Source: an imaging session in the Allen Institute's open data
# Seven cells dominate a patch of visual cortex during a familiar task, and the busiest fires between the pictures

In this patch of mouse primary visual cortex, the three most active neurons do most of their firing when the screen is blank. One fires just after a picture disappears. One fires in the middle of the grey gap that follows. The busiest of all climbs towards the moment when the next picture is due, by an amount that depends on which picture was last shown, and only if the mouse is running. Four other cells answer the arrival of a picture in the usual way. Most of the remaining 45 are close to silent for an hour, until a film comes on and some of them take over.

## The circuit and the experiment

Excitatory neurons in layer 2/3 of primary visual cortex receive visual input from layer 4 and the thalamus, combine it with signals about movement and context, and send the result to higher visual areas. Strong local inhibition keeps their firing sparse.

Here 52 such neurons were imaged in one plane, 175 µm deep, in a four-month-old female mouse. They expressed the calcium indicator GCaMP6f, which brightens when a cell fires. Response sizes are given as percentage changes in fluorescence. A "transient" is a peak at least five times the noise, about 16% in a typical cell, so single spikes are probably often missed. "Neuropil" is the mesh of axons and dendrites around the cells, and its signal includes some light from out-of-focus cell bodies.

The mouse watched one of eight natural pictures flash for 250 ms, again and again, with 500 ms of grey between flashes. It earned water by licking when the picture changed. Occasionally a flash was omitted, 165 times in all. The pictures were thoroughly familiar from 28 earlier sessions. Five minutes of grey screen came before and after the hour of work, and ten repeats of a 30-second film ended the session.

This mouse was a runner. For 58 minutes it ran 91% of the time, averaging 31 cm/s and braking to lick. In the last two minutes it stood still and all but stopped responding.

## 1. Seven cells report the picture as well as all 52

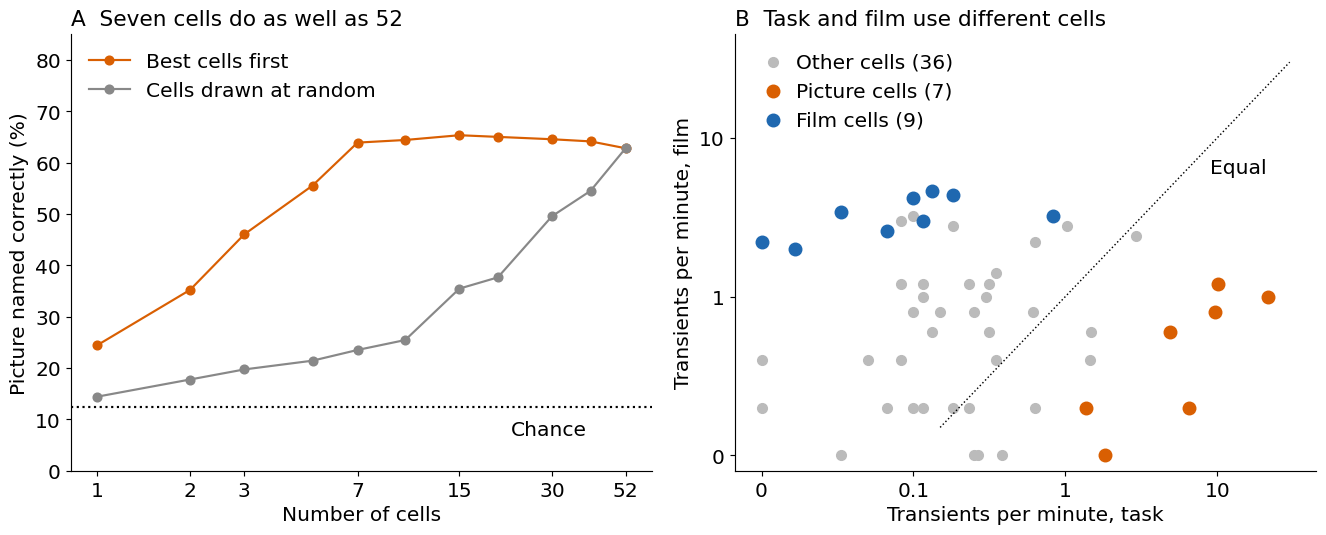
The median cell produced one transient every five minutes during the task. Seven cells, here called picture cells, produced 79% of all 4,282 transients, and one alone produced 31%. They were the top of a steep gradient. Picture identity accounted for 9–42% of the variation in the response of each of the seven, for 5% in the next cell, and for less than 3% in the rest.

From a single flash and the gap after it, the seven identified the picture 64% of the time, on stretches of the session not used to train the readout. Chance is 12.5%, and all 52 cells together reached 63% (panel A). The best single cell gave 25% and the best three 46%. Seven cells drawn at random gave only 24%. Running, pupil size, licking and brain movement together gave 17%, so the code is not a by-product of behaviour.

The other cells were not wholly blind. Counting faint effects, 20 to 37 of the 52 depended on the picture, according to the measure used, and the 45 quiet cells together reached 26%. Some of this may be stray light from the neuropil, which by itself identified the picture 55% of the time, or 38% using only patches far from the picture cells. The surrounding tissue thus carries plenty of picture information, which few of the imaged cells turn into strong firing.

A high firing threshold, enforced by inhibition, is a likely cause, although much of the field was dim and weak firing there would be missed. Other work on this task found that familiar pictures recruit fewer excitatory cells than new ones (Garrett and colleagues, eLife, 2020). This session had no new pictures, so it cannot show that learning produced the sparseness.

## 2. Some quiet cells are waiting for something else

The film barely altered the total number of transients: 1.3 per cell per minute, against 1.4 in the task. It changed which cells supplied them (panel B above). The picture cells fell from 8.0 to 0.6 transients per minute, and their share of the total fell from 79% to 6%.

Nine other cells followed the film reliably, with correlations between repeats of 0.23 to 0.85. No picture cell reached 0.2. These film cells rose from 0.16 transients per minute in the task to 3.3. One had given just eight small transients in the whole task hour, then brightened by 86–374% at the start of every repeat. A cell's activity in the first half of the task predicted its activity in the second half well (rank correlation 0.80), but task activity said nothing about the film (−0.11).

The mouse ran for only 43% of the film, but this does not explain the exchange. The film cells were about equally active whether it ran or stood, and the picture cells gave only 1.2 transients per minute even while it ran. Slow drift of the tissue is unlikely too. By the last two minutes of the task the tissue had nearly reached its final position, yet the picture cells still dominated and the film cells were still quiet. The pupil was 28% wider during the film, however, so arousal or screen brightness may have contributed.

In the film cells at least, silence in the task therefore looks like selectivity. Eight still pictures probably miss the features, including motion, that these neurons need. The true silent fraction is probably larger still, because cells that never fire tend to escape detection.

## 3. The response outlasts the picture

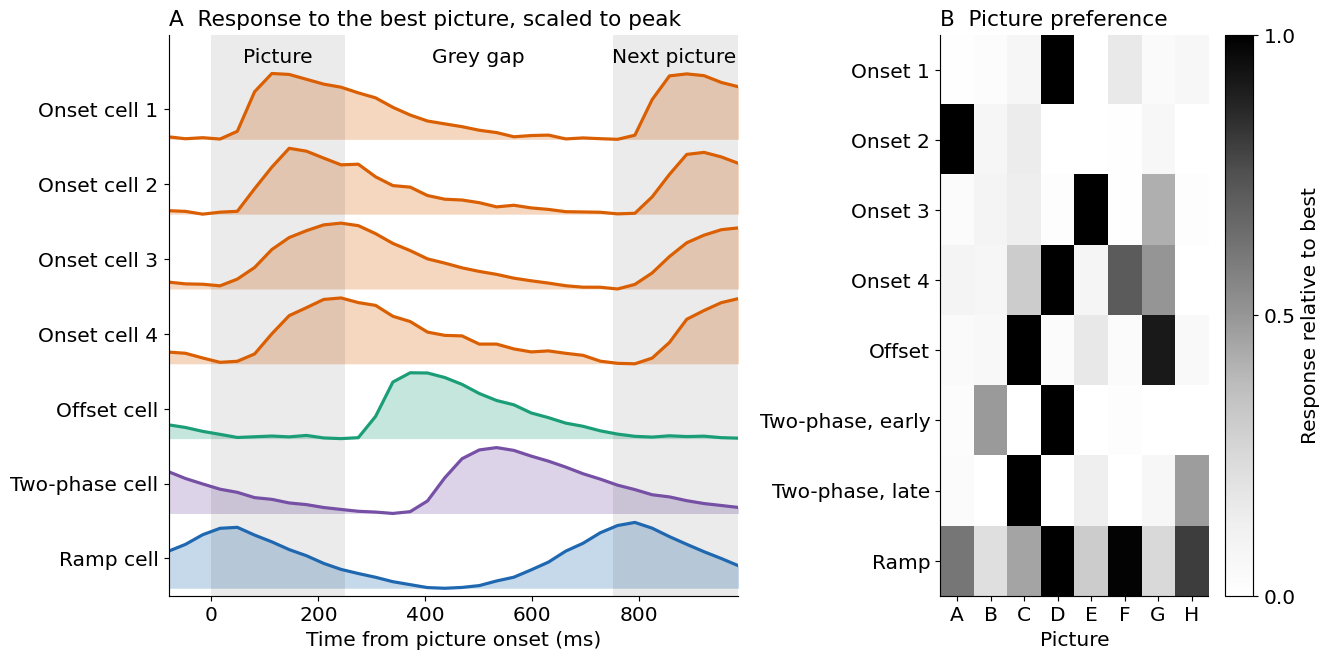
The seven picture cells fire at different points in the 750 ms cycle. Four onset cells reached half their peak 69, 92, 105 and 119 ms after their best picture appeared. The fastest shows as a thin streak and may be a nerve fibre rather than a cell body. An offset cell reached half its peak at 317 ms, which is 67 ms after the picture vanished, as brisk as the fastest onset response. A two-phase cell followed at 434 ms, and a ramp cell at 650 ms. These times agreed within 20 ms between earlier and later flashes, although the imaging rate limits their absolute accuracy to about 30 ms. The cells prefer different pictures (panel B), so no single picture ran the whole sequence, and none strongly drove more than four of the seven.

The late responses are fresh rises in calcium, so they cannot be the fading tail of an earlier response. They are also selective. The offset cell answered two pictures, C and G, and largely ignored the other six. The two-phase cell had two separate preferences: it fired during pictures B and D, but after pictures C and H. Firing inferred from the three late cells in the last 300 ms of the gap still identified the preceding picture 19% of the time. That is modest, but it beat all 200 shuffles, while the onset cells were by then at chance.

Dependence on movement varied from cell to cell, among early and late responses alike. The fastest onset cell responded equally at rest and at speed, but the slowest kept only about a fifth of its response at rest. The offset cell responded well at rest, although an abrupt stop halved its response. The late response of the two-phase cell was about halved at rest, and the ramp disappeared.

A simple mechanism could explain the offset cell. When a picture gives way to grey, every bright patch darkens and every dark patch brightens, so the disappearance is a stimulus in its own right. The two-phase cell's delay, about 180 ms after the picture ends, better suits a rebound from inhibition. Both explanations are guesses, and because the flash length never varied, a long delay from picture onset is not excluded. Either would leave a trace of the picture in the gap without any dedicated memory circuit.

## 4. One cell combines running with the picture just seen

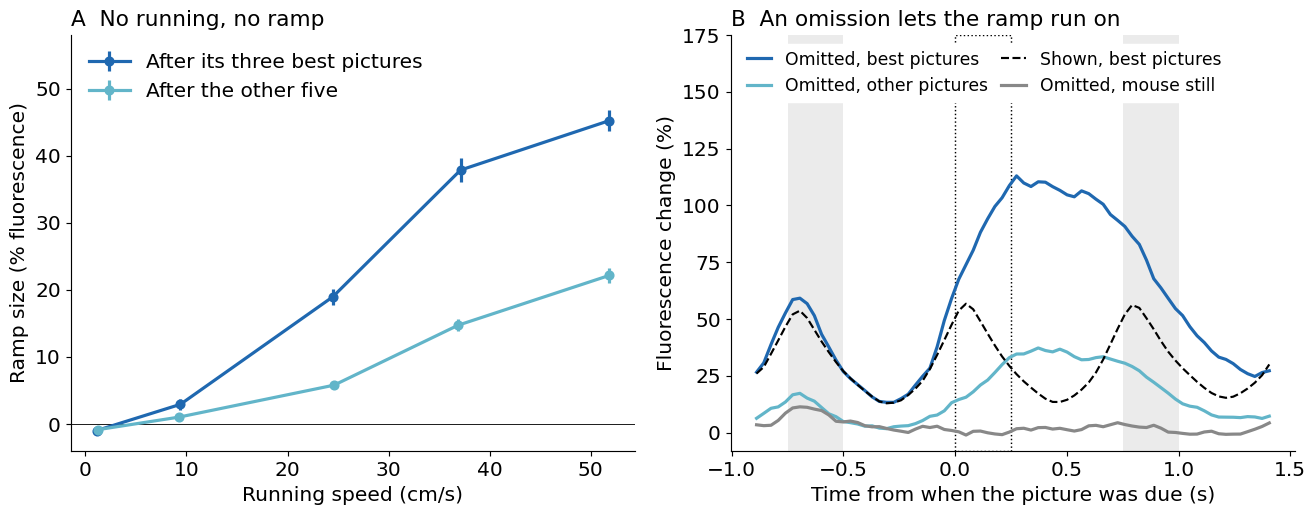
The ramp cell was the only strongly active neuron that pictures suppressed. All eight silenced it: its inferred firing fell to 2% or less of the level just before the flash. It then recovered late in the gap and climbed until the next flash cut it off.

Running acted as a gate (panel A). Below 5 cm/s there was no ramp after any picture. Above 45 cm/s the ramp reached 45% after the cell's three best pictures and 22% after the other five. At matched running speeds its size ranged from 12% to 44% across pictures, and this pattern held between the two halves of the session (correlation 0.94). Speed and picture together predicted 26% of the variation from gap to gap, while pupil size predicted under 1%.

The cell did not need the task. On the plain grey screen afterwards it gave 28 transients per minute during running and 2 at rest. Nor did it simply slip out of focus when the mouse stopped, since its resting brightness was nearly unchanged.

When a flash was omitted, this was the only cell that brightened by more than about 1% (panel B). In the running mouse it reached 58%, against 12% at the same moment after a real flash. In the still mouse it reached 2%. The omission response also reflected the preceding picture, averaging 107% after the three best and 35% after the rest. Inferred firing still differed about threefold 0.75–1.2 s after the picture had left the screen.

This could be read as a prediction of a particular picture, but a plainer account fits. Running excites the cell, each picture inhibits it, and release from that inhibition produces a rebound whose size depends on the picture. The rise began before the flash was due. Firing peaked about 0.2 s into the omission and then waned, with no second climb towards the next flash. The response also overshot the 16–20% seen during running on steady grey, as a rebound would.

Other work offers parallels. In this task, ramping is typical of the inhibitory cells that express the peptide VIP: 55% of them responded to omissions of familiar pictures, against 2.3% of excitatory cells (Garrett and colleagues, 2020). Electrical recordings suggest that omission responses in visual cortex are uninterrupted ramps (Nitzan and Buzsáki, Science Advances, 2025). That study found no picture-specific omission responses among cells tuned to a single picture, which makes this cell's dependence on the picture notable. Some layer 2/3 excitatory cells are thought to balance motor excitation against visual inhibition, probably delivered by somatostatin interneurons (Widmer, O'Toole and Keller, eLife, 2022). The ramp cell may be one of these. It is a single neuron, though, and only its genetic label identifies it as excitatory.

## 5. Onset responses flag a change, and a longer gap imitates one

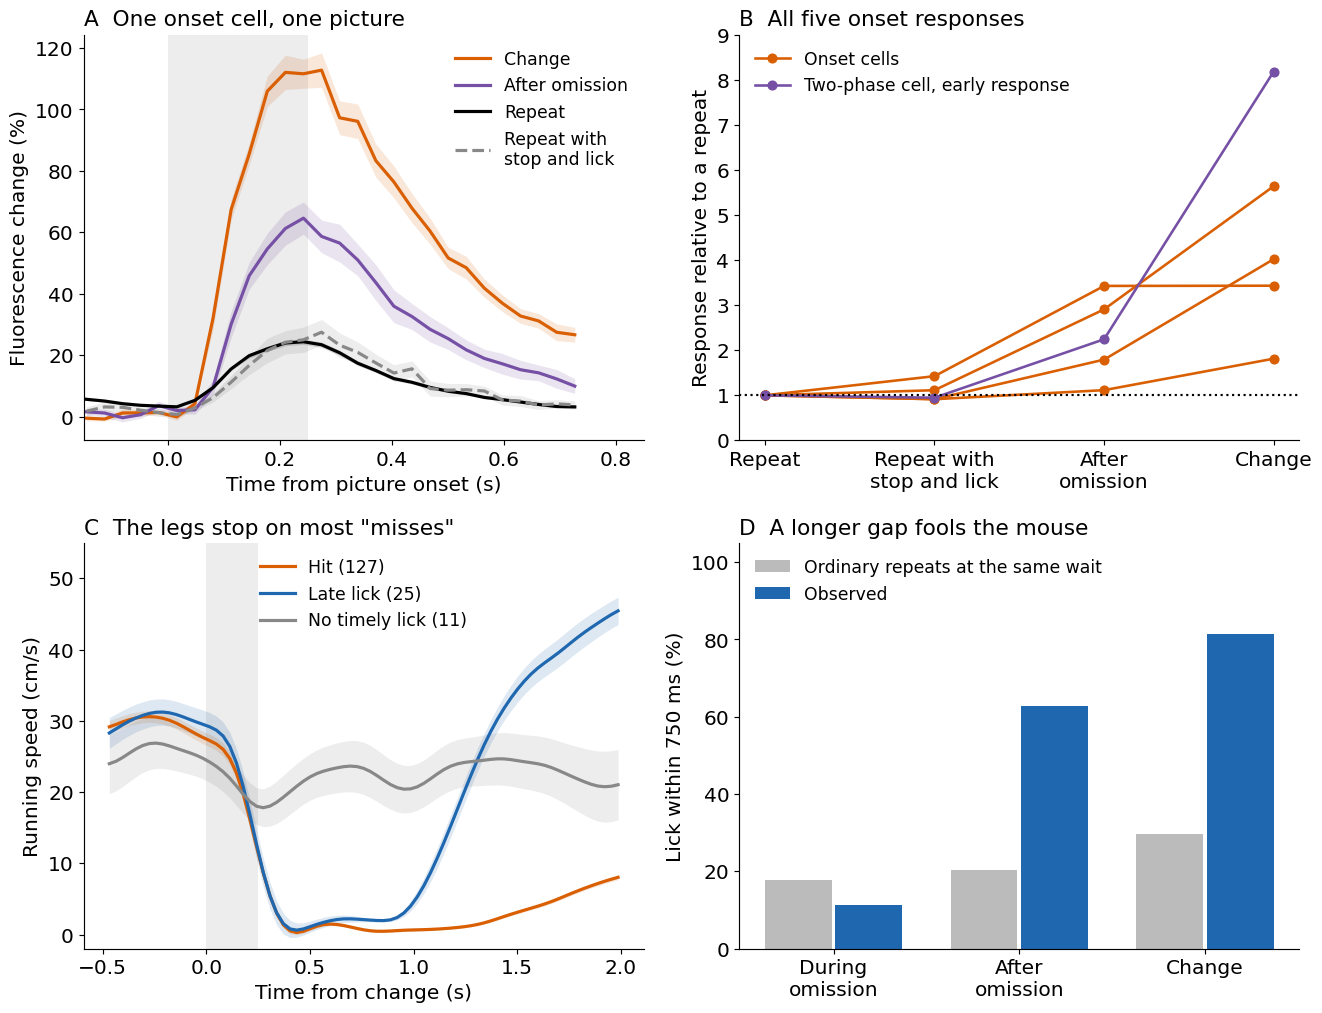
Five cells responded strongly at picture onset, counting the two-phase cell. When their preferred picture arrived as a change, they responded 1.8, 3.4, 4.0, 5.6 and 8.2 times as strongly as to its fifth and later repeats (panels A and B). Most of the drop came by the second flash. The neuropil showed a fourfold difference, so the effect extends well beyond these few cells.

Changes also make the mouse brake and lick, which might have explained the larger responses. But on 288 unchanged flashes the mouse braked and licked by mistake. Onset responses on those flashes were only 0.9–1.4 times their usual size. The enlargement follows the stimulus history.

The late responses did not grow at a change. The offset response was 1.2 times its usual size, not reliably different, and the two later responses nearly vanished. Braking weakens all three, however, and may hide a sensitivity to change. The offset response at a change was nearly three times its size on repeats during which the mouse also braked.

Adaptation is the probable mechanism: inputs used by one flash are still weakened when the next arrives, while a new picture uses rested ones. If so, a longer rest should partly mimic a change, and it did. After an omission stretched the gap from 0.5 to 1.25 s, the same old picture evoked 1.1–3.4 times the usual response, a reliable increase in three of the five cells.

The mouse was fooled as well (panel D). Among flashes on which it had not recently licked, it licked at 44 of the 70 that followed an omission, or 63%. Ordinary repeats after the same wait drew 20%, and real changes drew 81%. The empty slot itself drew only 11%. A model built on depressing synapses predicts this error, and other mice make it too (Hu and colleagues, PLoS Computational Biology, 2021). One result limits the link: the size of these cells' response after an omission did not predict whether the mouse licked on that occasion.

## 6. Most misses were seen, by the cortex and by the mouse

While it was working, the mouse scored 127 hits on 164 changes, or 77%. Yet on 25 of its 37 misses it licked 0.73–1.10 s after the change, just too late for the reward. On 24 of those 25 it had braked (panel C above). Its speed halved after about 210 ms, no later than the 240 ms on hits. The legs were on time and the tongue was late. Counting these trials, the mouse reacted to 93% of changes, against 39% of 23 sham changes, in which the picture stayed the same.

The onset cells agreed with the legs. For a given picture, their responses on late-lick trials were indistinguishable from those on hits. These failures therefore probably arose downstream, in turning a detection into a lick. On the 11 changes that drew no timely lick, the mouse mostly ran on and the onset responses were somewhat weaker. That difference rests on few trials, most of them late in the session.

The picture cells alone fall short of the animal's skill. Their first 260 ms of activity ranked a change above a repeat only 73% of the time, where chance is 50%. All 52 cells reached 77% and the neuropil 84%, even against repeats on which the mouse also braked. Picture H drove none of the five onset responses appreciably, yet the neuropil signalled changes to it clearly and the mouse caught 20 of 21. The decision probably draws on a much larger population than these few active cells.

## 7. The cells mostly fluctuate alone, apart from one pair

Once the picture was accounted for, the average correlation between two cells' flash-to-flash fluctuations was 0.09. It fell to 0.03 when leftover neuropil signal was removed, and was 0.01 among the picture cells. No large assembly stood out.

The clearest exception was the offset cell and the two-phase cell, which lie about ten cell widths apart. After picture C, their responses rose and fell together with a correlation of 0.36 over 471 flashes, where chance stayed within about 0.12. Running, pupil size, gaze and brain movement did not explain it. Both cells also varied with distant neuropil, and allowing for this reduced their correlation to 0.15–0.26. They probably share in a wider burst of activity that follows this picture's disappearance. A direct connection between them is not required.

One apparent pair of cell groups was most likely false. After hits, 22 quiet cells brightened and 15 dimmed by up to a few percent, as if excited or suppressed by reward. But unrewarded stops produced the same pattern, and each cell's sensitivity to small shifts of the brain predicted it closely (correlation 0.84). Braking moves the tissue. For the same reason, running speed seemed readable from fluorescence, with 41% of its variation explained. Inferred firing explained only 12%, and 2% without the ramp cell.

## What this patch suggests

In this one mouse, each familiar picture strongly drove very few neurons, some during the flash and some after it. The early responses marked what had appeared and how recently it had been seen. The late responses marked what had just gone, and the latest appeared only when the animal was running. The late responses rest on one strongly active cell of each kind, so the session shows that such cells exist without showing how common they are. Whether the mouse uses them is unknown. Its readiness to lick after a long gap would fit a decision based on adapting onset responses, but that link remains a guess.

